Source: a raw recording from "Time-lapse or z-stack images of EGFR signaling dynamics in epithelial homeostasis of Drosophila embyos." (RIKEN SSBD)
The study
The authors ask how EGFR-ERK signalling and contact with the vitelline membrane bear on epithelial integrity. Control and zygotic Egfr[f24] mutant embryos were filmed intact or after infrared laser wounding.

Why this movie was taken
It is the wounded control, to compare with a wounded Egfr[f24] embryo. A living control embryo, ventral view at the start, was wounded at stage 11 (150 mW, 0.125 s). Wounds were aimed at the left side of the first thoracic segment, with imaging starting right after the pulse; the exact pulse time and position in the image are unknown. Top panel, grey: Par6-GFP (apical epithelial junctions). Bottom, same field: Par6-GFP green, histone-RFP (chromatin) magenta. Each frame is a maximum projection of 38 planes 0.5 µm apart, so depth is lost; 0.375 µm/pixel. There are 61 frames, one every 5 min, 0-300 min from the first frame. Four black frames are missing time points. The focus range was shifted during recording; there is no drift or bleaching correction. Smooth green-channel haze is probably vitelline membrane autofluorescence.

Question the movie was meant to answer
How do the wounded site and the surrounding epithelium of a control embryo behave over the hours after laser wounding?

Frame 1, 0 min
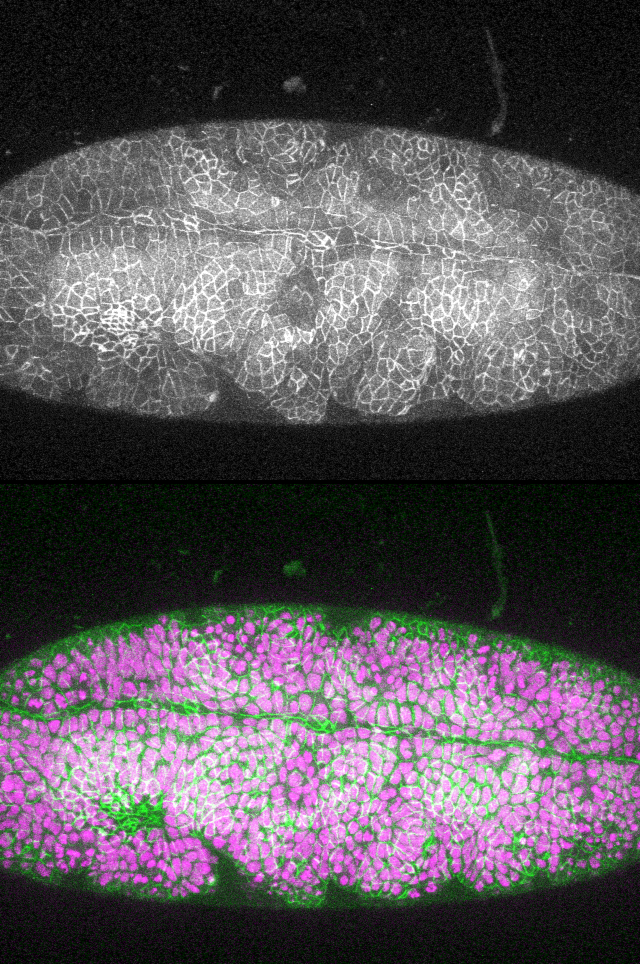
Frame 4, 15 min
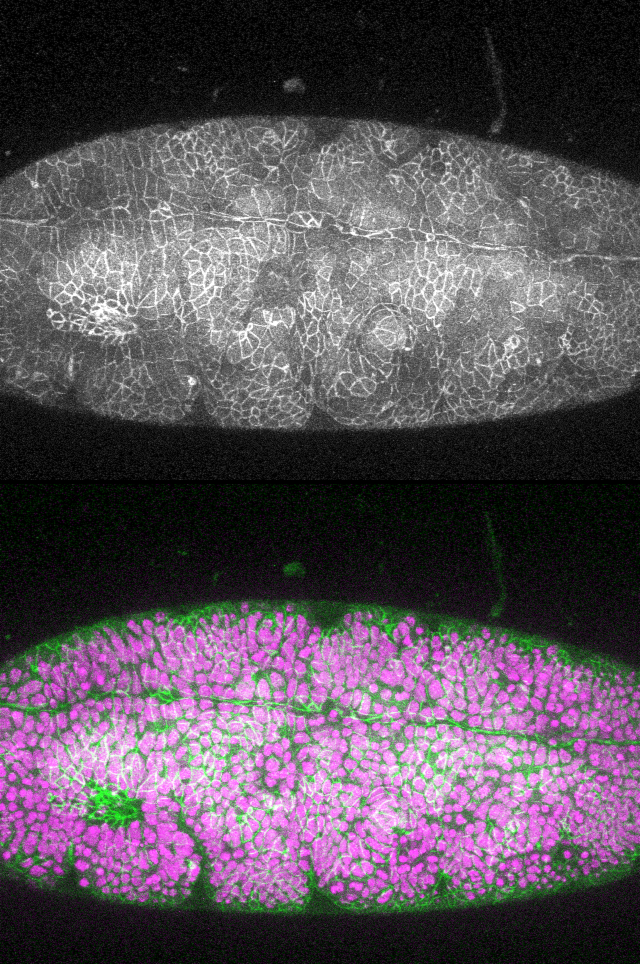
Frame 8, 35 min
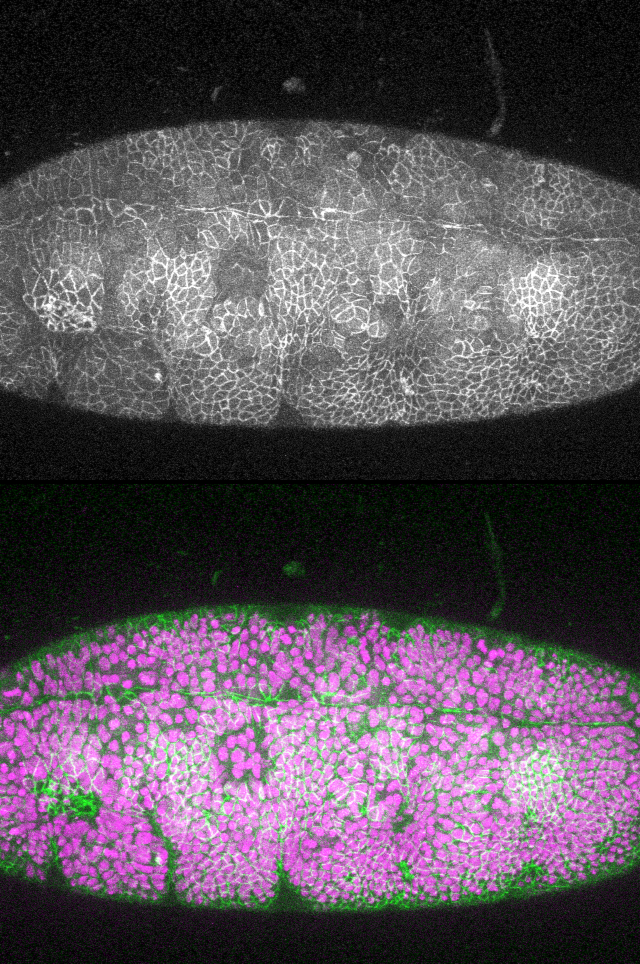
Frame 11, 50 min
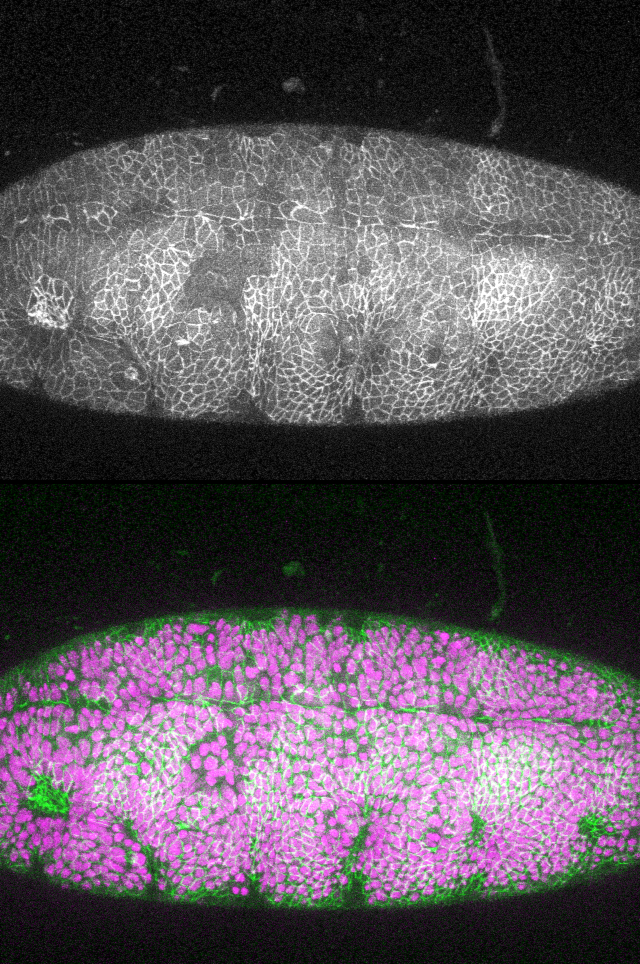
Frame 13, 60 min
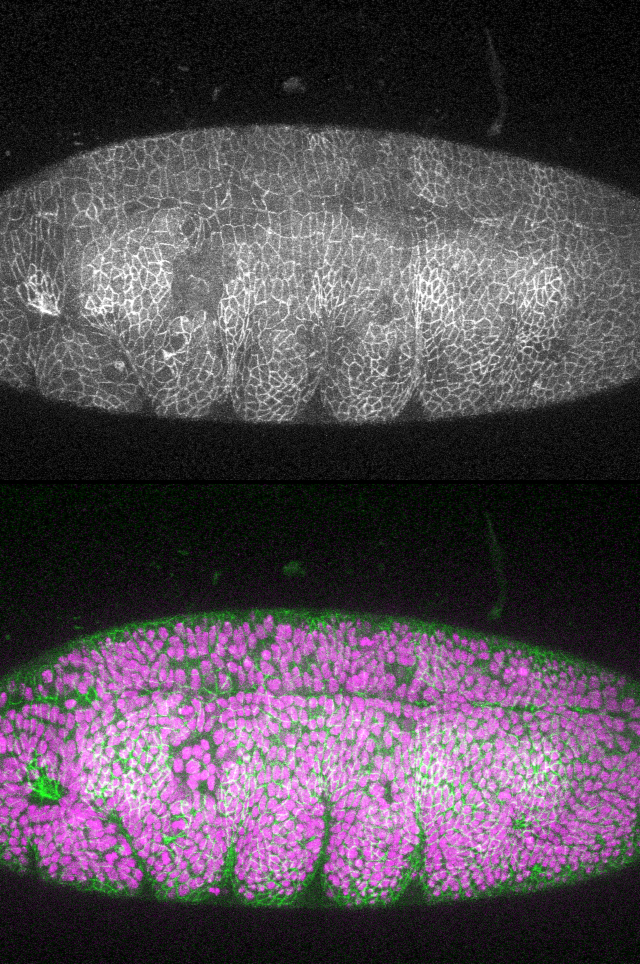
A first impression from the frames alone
The candidate wound in a control embryo grows first, then deforms passively with its segment and shows no visible closure for three hours. Seen: the Par6-poor patch widens from about 15 to 20-22 µm along the axis between 15 and 50 min, while neighbouring tissue moves evenly and the Par6 trace inside keeps its length. It narrows to about 13-15 µm by 85 min, when its segment is compressed, and stops narrowing when compression eases. At 180 min it is an oval of about 15 by 30 µm. No continuous Par6-rich rim or junctional network across it is seen. Established: many embryonic epithelial wounds close within a few hours, often with an actomyosin cable that Par6 need not report. Inference: retraction mechanics set the gap's shape more than repair does, so narrowing during retraction could be mistaken for healing. The gap may alternatively be covered by thin cells with weak Par6.

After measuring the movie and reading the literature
Unclosed laser wound carries a frozen cell cluster
In one wounded fly embryo the gap in the surface layer first grew, then narrowed while its body segment was squeezed, and showed no visible closure for about three hours, while a cluster of probably heat-killed cells inside it travelled with the tissue and kept its shape for most of that time.

Three things could not be tested: whether the cells in the wound are dead, whether they are stiff, and whether a thin sheet or myosin ring lies beneath. One test, whether narrowing stops at the cell cluster, went against my earlier reading.

In the one wounded control, the Par6-poor patch in T1 behaves broadly as the first reader said. Its area rises from about 330-410 um2 in the first 15 min to about 640 um2 by 35 min, falls to about 460 um2 by 85 min, and remains near there to 165 min. No junctional network crosses it. My widths are larger than the reader's: 18.8 um at 85 min and 14 um only at about 135 min.

The reader linked this shape to retraction. Width of lateral T1 and width of the patch fall together at 45-75 min (r = 0.96, n = 7) and are weakly related afterwards (r = 0.52, n = 8). Over all 17 frames r is 0.74, but differences between sampled frames give 0.45. At 15-45 min T1 is constant while the patch grows about 1.6-fold, so growth is not segment stretch. Narrowing during retraction could indeed be mistaken for healing, but cause is untested.

The reader missed that the patch is not empty. It contains about a dozen nuclei in a frozen pattern. Nine of 9 tracked nuclei kept their spacing to 75 min (rms change 0.61 um). In seven nearby windows 7 of 37 could be tracked, and the one usable window changed by 1.77 um. The cluster travels about 87 um with the tissue and breaks up from about 165 min. I infer heat-killed, coagulated cells. While T1 narrowed about 40%, the cluster extent changed about 4%. However, the patch margin stayed about 7-11 um wider in total than the cluster at 75-115 min, so the data do not show the cluster stopping it.

The one other wound, in an Egfr[f24] embryo, has a similar cluster (5 of 5 nuclei tracked), but it loosens by 75-90 min, and that gap enlarges.

The projection merges depth: it can hide a sheet under the cluster, and overlapping layers may lower the control correlations. It is unlikely to create a patch with sharp junctions around it.

The likely source paper reports local damage and detachment for over an hour, without a size course or cluster in the passages read. Infrared cauterization tethering cells to the vitelline membrane is known; a cluster carried along by the tissue is a modest variant.

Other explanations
1. The reader's version, a gap shaped by its segment. Supported for 45-75 min (r = 0.96, n = 7) and weakly after (0.52, n = 8), including slight re-widening at 95-110 min as T1 relaxes. Not supported for 15-45 min, when T1 is constant and the patch grows. The cluster itself is not deformed. As a full account about 0.2.

2. Active narrowing by a myosin ring that happens to coincide with retraction. The paper reports myosin cables at 10 min in similar wounds. Par6 cannot show this. About 0.2, and it can act together with retraction.

3. Tissue detached from the vitelline membrane and basally displaced, with weak junction signal. The paper reports such detachment for over 1 h. Compatible with the cluster. About 0.4 as a contributor.

4. A thin healed sheet under the cluster. Not excluded by Par6 in a projection. About 0.25.

5. Projection or focus artefact for the patch itself. Under 0.05, because surrounding junctions are sharp. For the cluster's stillness about 0.05: bright nuclei can dominate a projection, but the pattern moves with the tissue and stays intact.

6. A normal Par6-poor structure. About 0.05. No unwounded movie was available to exclude it directly.

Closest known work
Nearest: PMC10108703 (opened in part), same experiment and very probably the same embryo. It reports local damage and prolonged detachment. Left as new, from the passages read: the size course against T1 width and the frozen cluster that is later lost.

PMC7005178 (opened, passages): infrared femtosecond cauterization makes immobile tissue boundaries by tethering cells to the vitelline membrane, and cauterization alone does not make a fixed boundary. Here the cluster moves about 87 um by 165 min, so it is not an immobile boundary.

PMC3226689 (opened, passages): stage 15 ventral laser wounds close in 110-128 min in controls (n=3) with an actomyosin cable. Different stage, laser and marker.

PMC12731943 (opened, passages): late embryo ectoderm wounds close at about 6.2 um2/min with strong cell shape change. Different stage, with modelling.

PMC3994776 (not opened, search abstract only): shape changes of cells behind the wound edge contribute to repair.

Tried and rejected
- My earlier claim that narrowing stops close to cluster width: withdrawn. Patch 18.8 um against cluster 11-12 um at 75-85 min; they approach only at about 135-145 min (14.1-14.4 against 10.9-13.9 um).
- Passive segment stretch as the cause of early growth: rejected at the level of lateral T1 width, which is flat at 15-45 min.
- An immobile tether to the vitelline membrane: rejected, the cluster moves from x=297 to x=65 px.
- Duplicated frames: rejected, neighbouring windows in the same frames change.
- Deciding closure after cluster break-up: abandoned, the region fades and leaves the field.
- Pair distances in control windows: mostly unusable, since only 7 of 37 nuclei survived tracking. Failure may reflect overlapping layers as well as rearrangement.
- A lasting frozen cluster in the mutant: not supported beyond about 50-75 min.
- Single-frame ray-cast widths and the rising dark-ring fraction after about 125 min: not relied on.

